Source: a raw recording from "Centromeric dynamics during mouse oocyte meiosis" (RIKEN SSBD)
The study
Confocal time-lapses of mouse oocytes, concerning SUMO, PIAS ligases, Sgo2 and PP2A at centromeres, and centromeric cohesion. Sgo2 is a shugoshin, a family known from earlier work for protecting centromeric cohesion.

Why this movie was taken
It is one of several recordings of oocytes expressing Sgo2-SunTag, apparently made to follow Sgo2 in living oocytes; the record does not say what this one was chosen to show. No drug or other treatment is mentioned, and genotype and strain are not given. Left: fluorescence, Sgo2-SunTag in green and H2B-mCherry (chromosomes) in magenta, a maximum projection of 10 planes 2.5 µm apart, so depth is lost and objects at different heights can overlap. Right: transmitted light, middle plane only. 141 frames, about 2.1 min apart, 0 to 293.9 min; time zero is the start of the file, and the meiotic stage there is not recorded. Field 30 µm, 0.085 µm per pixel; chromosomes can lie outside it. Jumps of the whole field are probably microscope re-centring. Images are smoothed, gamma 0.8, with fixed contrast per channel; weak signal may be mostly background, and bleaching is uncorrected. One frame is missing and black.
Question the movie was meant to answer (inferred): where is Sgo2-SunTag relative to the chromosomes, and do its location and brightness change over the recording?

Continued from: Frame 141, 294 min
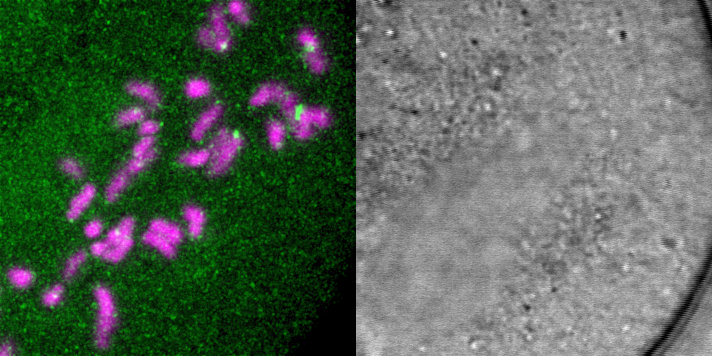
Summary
The oocyte uses spindle pull against cohesion to align chromosomes, then releases arm cohesion to part homologues. From 0 to 34 min, bivalents jostle and align along one axis, with Sgo2 foci mostly at their tips, consistent with centromeres under opposing pull. The group breaks up at 36 min, and by 40 min two homologue sets stand about 15 µm apart: anaphase I. They reach about 25 µm by 46 min. Sgo2 foci nearly vanish from both.

By 55 min a furrow outlines the probable first polar body. Its chromosomes pack together, turn by 92 min, then loosen from 99 min and disperse by 166 min. The oocyte's own set leaves view by 52 min, is glimpsed at 143 min and is back by 164-166 min, condensed and carrying Sgo2, in a prometaphase II-like state. A partial plate forms around 197-204 min, scatters by 254 min, regroups into three clusters by 265 min and scatters again by 294 min. Neither a stable plate nor anaphase II is seen.

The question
The movie answers partly. Location is fairly clear: Sgo2 forms compact foci at chromosome tips or where lobes meet, as expected of centromeres (0, 23, 178 and 294 min), although no centromere marker confirms this and projection can place foci falsely over chromatin.

Sgo2 does change. Foci are still near their earlier brightness at 36 min, drop at 38 min and are almost gone at 40 min. On the polar-body set they stay absent until about 122 min, then return only weakly. They are strong on oocyte chromosomes from 164 min to the end. The diffuse signal in the oocyte is as high at 174 min as at the start, so bleaching cannot explain the loss. Reloading itself was not seen here, but in two other oocytes of the series (L10 and L24), whose oocyte set stays in view, foci fade at anaphase I and return about 75-90 min later as chromosomes individualise. Within the second stage the brightest foci dim by about 30% between 174-185 and 273-294 min without a fall in H2B or diffuse signal. Isolated bodies show no steady trend after about 190 min, so overlap and depth may contribute. Sgo2's protective role was not tested.

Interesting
1. Sgo2 foci fade as homologues part, mostly between 36 and 42 min, rather than clearly before. The three other oocytes also lose their foci at anaphase I, and where the splitting is caught (L10, L18) foci are still visible in that frame. Sgo2 may be released or degraded at anaphase onset. Confidence is high for loss, low for its exact order. Test with faster, finely sectioned imaging, proteasome inhibition and fixed endogenous Sgo2.

2. From 164 min, oocyte chromosomes carry clear Sgo2 foci while polar-body chromosomes show only weak, occasional ones, though both sets have individualised and have similar H2B signal. Another polar body (L18) also regains only faint, transient foci. The larger cell may supply more Sgo2 or have different kinase activity. Confidence is moderate. Test by quantifying both compartments in many oocytes and staining for endogenous Sgo2 and PP2A.

3. Oocyte chromosomes fail to hold a plate. About 20 bodies outside the cluster at 254 min suggest that some sisters separated despite Sgo2, although roughly 40 lobes in all would also fit 20 splayed dyads. One other oocyte (L24) scatters its chromosomes too, but another (L10) gathers them compactly, so tagged Sgo2 alone does not always cause this. A disorganised spindle, or interference from the tagged protein at some level, could contribute. Confidence is low to moderate. Test with chromosome spreads stained for centromeres and Rec8, a tubulin label and untagged controls.

